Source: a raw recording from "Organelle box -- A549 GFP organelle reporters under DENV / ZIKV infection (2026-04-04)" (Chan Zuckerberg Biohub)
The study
Live A549 human lung adenocarcinoma cells, each well carrying one GFP-tagged organelle marker, were imaged in 3D every 6 h on a spinning-disk confocal, either uninfected or infected with Dengue or Zika virus. The collection allows organelles to be compared across these conditions.

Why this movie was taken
It is one uninfected control field (well B4) of the GOLGA2 line, which has two replicate wells per condition; it was not chosen for what it shows. Left panel: GFP-tagged GOLGA2, a marker for the Golgi apparatus, as a maximum projection that may not span the cells' whole depth. Right panel: the same field in label-free phase, one plane, reconstructed from brightfield. There are 5 frames, at 0, 6, 12, 18 and 24 h after the first frame. Filming began a few hours after virus was added to the infected wells; no virus was added here. Scale 0.352 µm per pixel. Fluorescence is reduced in size and shown with gamma 0.7 and fixed contrast; the brightest parts can saturate. Bleaching, drift and focus are uncorrected. Cells can move, divide or detach unseen between frames.

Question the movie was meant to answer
Without virus, what do the Golgi marker's distribution and brightness, and the cells' number and shape, look like over 24 h, as a baseline for the infected wells?

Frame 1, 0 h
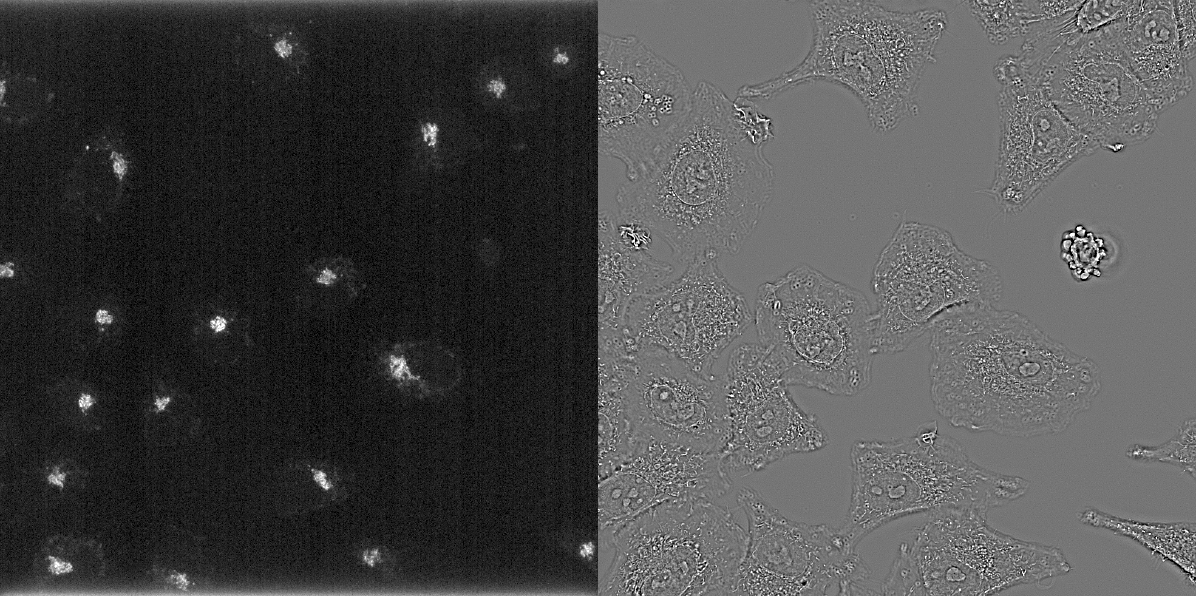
These A549 lung carcinoma cells are in interphase, and each keeps its Golgi as a single ribbon beside the nucleus. GOLGA2 (GM130) is a matrix protein on the cis face, where cargo arrives from the ER. From other work, it helps tether incoming vesicles and link stacks, while dynein gathers the stacks along microtubules near the centrosome. At mitotic entry, its phosphorylation contributes to Golgi disassembly, so marker shape can report both secretory organisation and cell cycle state.

Dengue and Zika virus replicate on ER membranes, and their particles mature while passing through the Golgi. This uninfected field tests how much Golgi shape, marker level and cell number vary without virus.

Now most cells carry one compact GOLGA2 cluster, and the close-up resolves knotted ribbons, some loose and branching, others tightly balled. Fainter signal surrounds some nuclei, perhaps marker in the ER or peripheral Golgi elements, or cell autofluorescence. The cells are flat and well spread, with distinct nucleoli and open substrate left to grow into; none is clearly in mitosis. One rounded, heavily blebbed cell has only a dim, diffuse signal and no Golgi cluster, so it is probably dying or dead, showing that some death occurs without virus.

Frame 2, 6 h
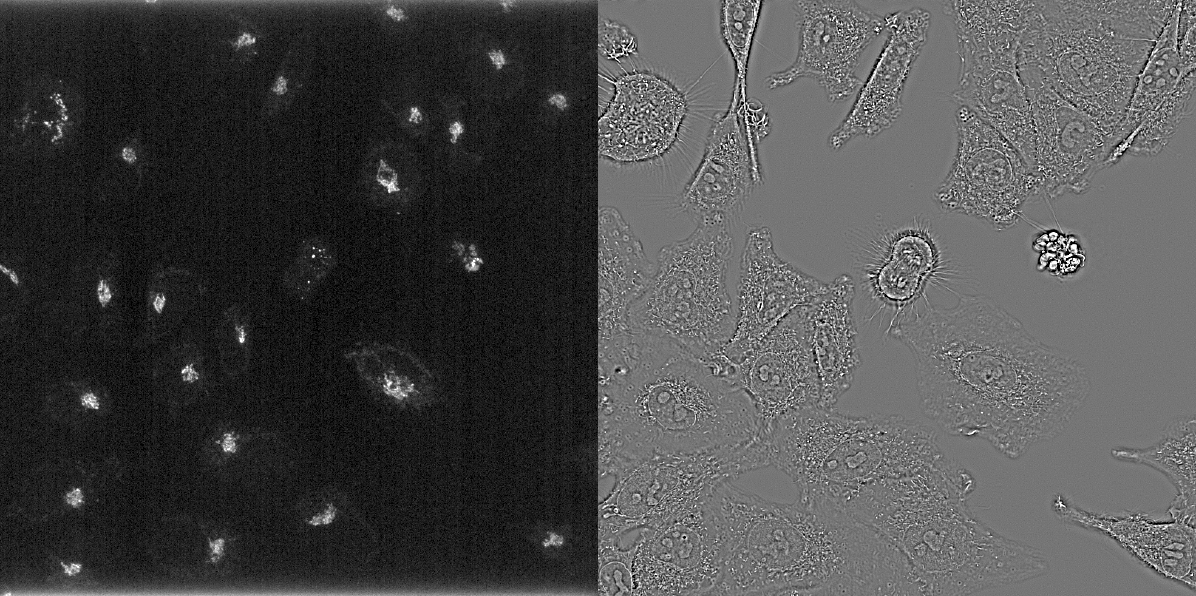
At least one cell is dividing, and its Golgi has come apart as mitosis requires. Near the field's centre, a rounded two-lobed cell, held by retraction fibres, is pinching in two. Its GOLGA2 is now faint haze plus scattered spots, mostly in one lobe. From other work, mitotic kinases unlink and vesiculate the ribbon, and phosphatases later let each daughter rebuild one.

A large rounded cell near the upper left edge, also ringed by fibres, has its Golgi strung out in pieces; it may be entering or leaving mitosis, though an abnormal large cell is possible. Where one broad cell lay at the top, two narrower cells each carry a compact Golgi, so they are probably daughters.

More clusters are visible overall, consistent with proliferation, though migration contributes. Interphase ribbons stay perinuclear but vary: one forms an open loop, another extends around its nucleus.

The blebbed cell now has bright clumps matching its blebs, probably trapped marker or autofluorescence rather than a rebuilt Golgi. Scattered or bright signal alone therefore cannot indicate infection.

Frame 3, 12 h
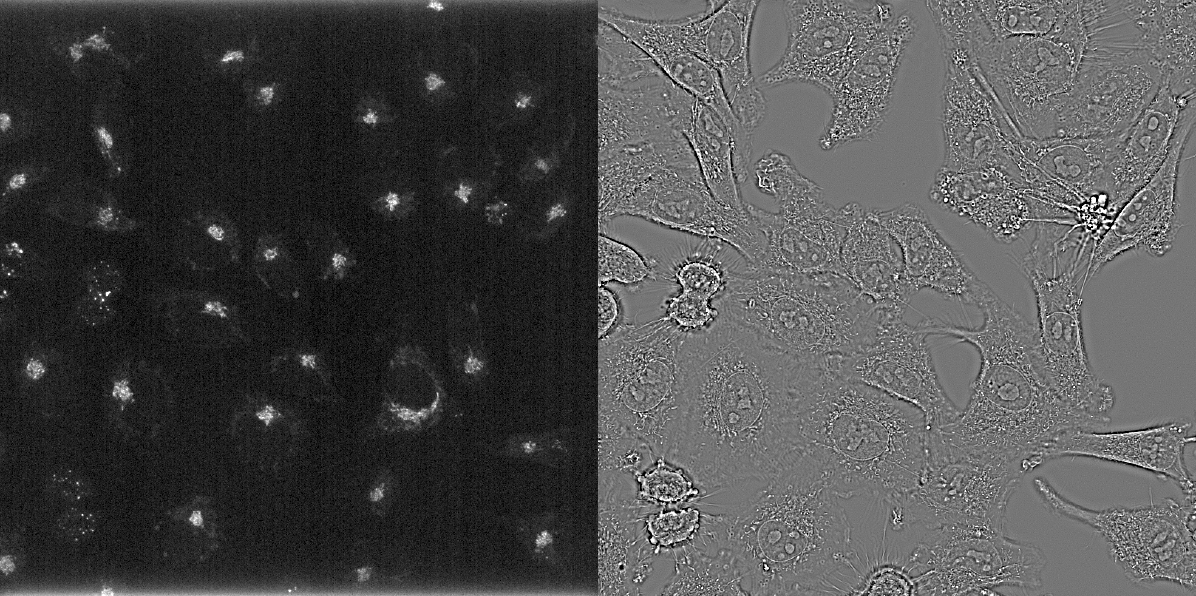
Proliferation is now more obvious, with several cells caught at different stages of division. On the left side of the field, one rounded pair is still joined at a pinched waist and a second is almost fully cleft; both have GOLGA2 in dispersed spots across both halves instead of a ribbon, so cleavage runs ahead of ribbon rebuilding. In the pinched pair the brightest spots lie at the waist, perhaps the smaller Golgi that, in other cells, re-forms beside the midbody before joining the centrosomal one (PMC4679863). A third pair, cut off by the left edge, holds larger clumps, and one of its cells is already drawing out to a point, so it is probably later, with fragments fusing. A rounded, fibre-ringed cell at the bottom edge may also be mitotic.

Where the cell was dividing at 6 h, two adjacent flat cells each carry a compact Golgi. If they are its daughters, ribbon rebuilding and respreading finished within 6 h.

More Golgi clusters are present and cells cover more of the substrate, though migration may contribute. The large cell right of centre has narrowed, and its Golgi now curves along one side of the nucleus, so ribbons remodel without mitosis. The blebbed cell has dimmed among neighbours' fibres, as expected for a dead cell. The large rounded cell at upper left can no longer be identified, leaving its state unresolved.

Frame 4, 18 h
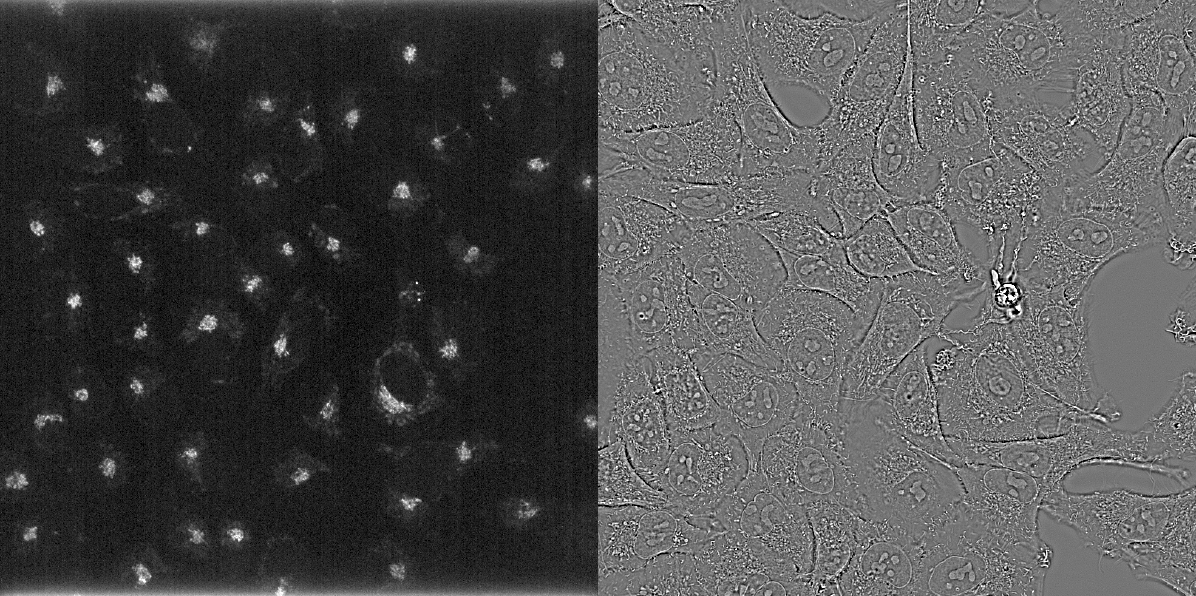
The population has moved from a cluster of divisions back to interphase, and the new cells have rebuilt compact but smaller Golgi. On the left, where rounded pairs carried scattered GOLGA2 spots at 12 h, flat cells now each hold one juxtanuclear cluster. This supports mitotic dispersal being reversible within one interval, though 6 h sampling prevents tracing lineages.

Clusters have risen from about 35 to 47, while the marker signal in a typical one has fallen to about 70% of its 0 h value, with smaller area and lower peak. Much of this is probably daughters sharing the parental Golgi. The large cell right of centre, which has not visibly divided, has not lost total signal, so bleaching alone is an unlikely cause, though one cell is weak evidence.

The cells fit more tightly together, having filled most gaps except on the right. No division is clear now; a thick-edged cell at the right edge keeps a compact Golgi and is probably in interphase.

The large cell still has a broad Golgi crescent hugging its nucleus, so this extended form persists. The probable dead cell is now a compact body with spotty signal, about 40 µm from where it lay at 12 h, perhaps tugged by its neighbours' attached fibres.

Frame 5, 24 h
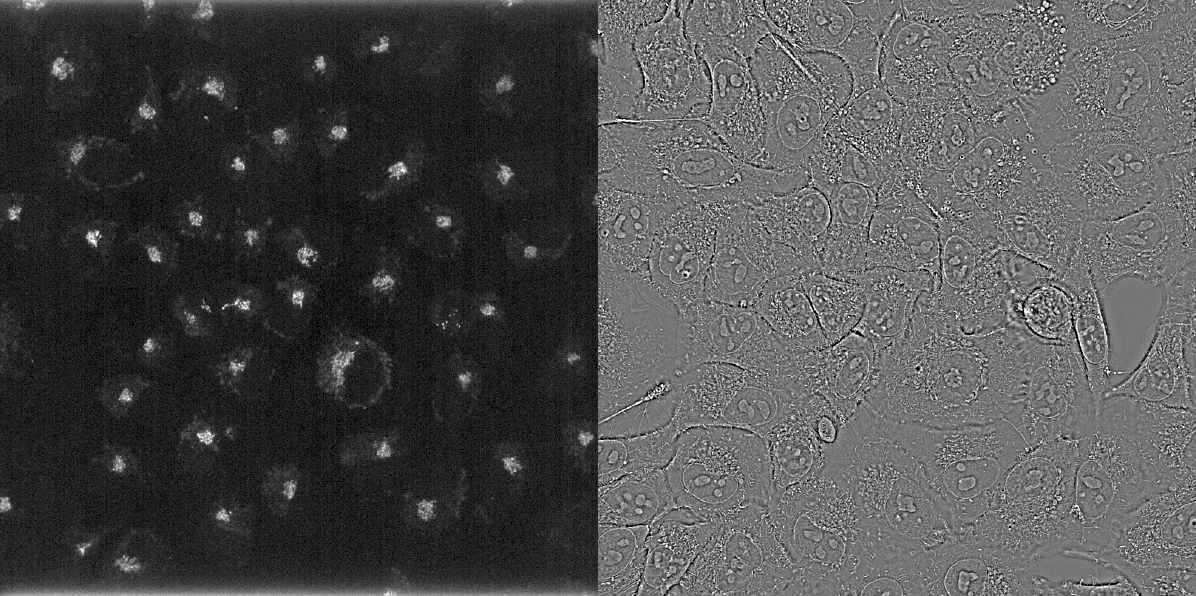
The culture has entered a quieter stretch: at about 47, Golgi clusters are as numerous as at 18 h, and signal per Golgi has levelled off too, although uninterrupted rearrangement of cells, and traffic across the field edges, could hide divisions. Most cells still keep a compact juxtanuclear GOLGA2 cluster. The layer has closed much of the right-hand gap, and at the left edge a broad cell spreads a thin, ridged lamella.

Two small, abutting cells left of centre have looser Golgi, one sending out a thin strand, with a separate fragment between them. They are probably recent daughters still gathering Golgi pieces, but interphase remodelling is possible.

The large cell's Golgi has moved around its nucleus as a broad mass with a faint perinuclear ring, so the extended form persists while its position changes. Near the last position of the dead cell lies a larger round cell, about 17 µm across, with no visible nuclear outline and GOLGA2 in haze and scattered spots. It is probably in mitosis, since dense material resembling the dead cell's remains lies beside it, though swollen remains are possible. Near the top right, a cell edged with round vesicles shows only faint marker and no cluster; it may be unhealthy, weakly expressing or lying above the imaged depth.

Without virus, then, the baseline is compact Golgi whose size and signal per cell fall as the culture fills, plus occasional extended or scattered forms from cell cycle, cell size and death.

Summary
GOLGA2 sits on the cis-Golgi, where ER cargo arrives. In interphase these cells gather their Golgi beside the nucleus, and from other work, microtubules, dynein and matrix tethers hold it there. At 0 h spread A549 cells each carry one compact cluster, while one blebbed, probably dead cell has none. By 6 h a cell near the centre is pinching in two with its marker dispersed into haze and spots, as expected when mitotic kinases take the ribbon apart. At 12 h three dividing pairs hold spots or larger clumps, probably successive stages of Golgi reassembly. By 18 h flat cells with compact clusters occupy those areas, so rebuilding probably takes less than one interval, although lineages cannot be traced. Clusters rise from about 20 to about 47 by 18 h and then level off, as the cells fill most of the open substrate. Over the same time the signal in a typical Golgi falls by about 30%, as expected if daughters share the parental Golgi. One large cell instead keeps an extended Golgi that shifts around its nucleus through 24 h.

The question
The movie answers this partly. Without virus, the marker stays mostly in one compact juxtanuclear cluster per cell in every frame. Dispersal accompanies visible division at 6 and 12 h, and extended forms occur in a few interphase cells. Signal per Golgi drops by about 30% between 0 and 18 h, with smaller area and lower peak, then holds to 24 h; three uninfected fields in two wells show a similar fall over 24 h. Division into smaller cells probably explains much of it. The large cell that did not visibly divide kept its total signal, which argues against bleaching as the sole cause, but bleaching, saturation and projection depth are uncorrected. Cluster number more than doubles between 0 and 18 h and is similar at 24 h; division contributes, but so may migration. Cells change from spread with free edges to smaller and closely packed by 18 to 24 h. Infected wells should therefore be compared at matched time, density and mitotic fraction, because a dimmer or smaller Golgi arises without virus.

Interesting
1. The large cell right of centre keeps a broad Golgi throughout, with about twice the typical signal already at 0 h. Its nucleus is ordinary in size at 0 to 6 h but reaches roughly 300 µm² at 24 h, against about 200 to 225 µm² in three other cells measured. It may have kept growing through S and G2 without dividing, or have become polyploid. The persistent form is fairly clear, assuming it is the same cell; the cause is a guess. DNA content, centrosome staining and Golgi volume from the 3D stacks would test it.

2. Several divisions coincide at 12 h, with none clear at 18 h. Other uninfected fields show rounded or dividing cells at different times, including several at 18 and 24 h in one field of another well, so chance in a small field is more likely than synchrony from plating or a medium change. Confidence is moderate. Mitotic counts across all control fields, or a FUCCI reporter imaged every 10 minutes, would decide.

3. The dead cell lingers among its neighbours' fibres until at least 18 h, and its signal rises from almost nothing to bright clumps at 6 h. Neighbours may be pulling it or beginning to engulf it, and the clumps may be autofluorescence, or the body may have settled into the imaged depth. Confidence is moderate for contact, low for engulfment. Annexin V, a membrane dye, faster 3D imaging and unlabelled dying cells would test these ideas.

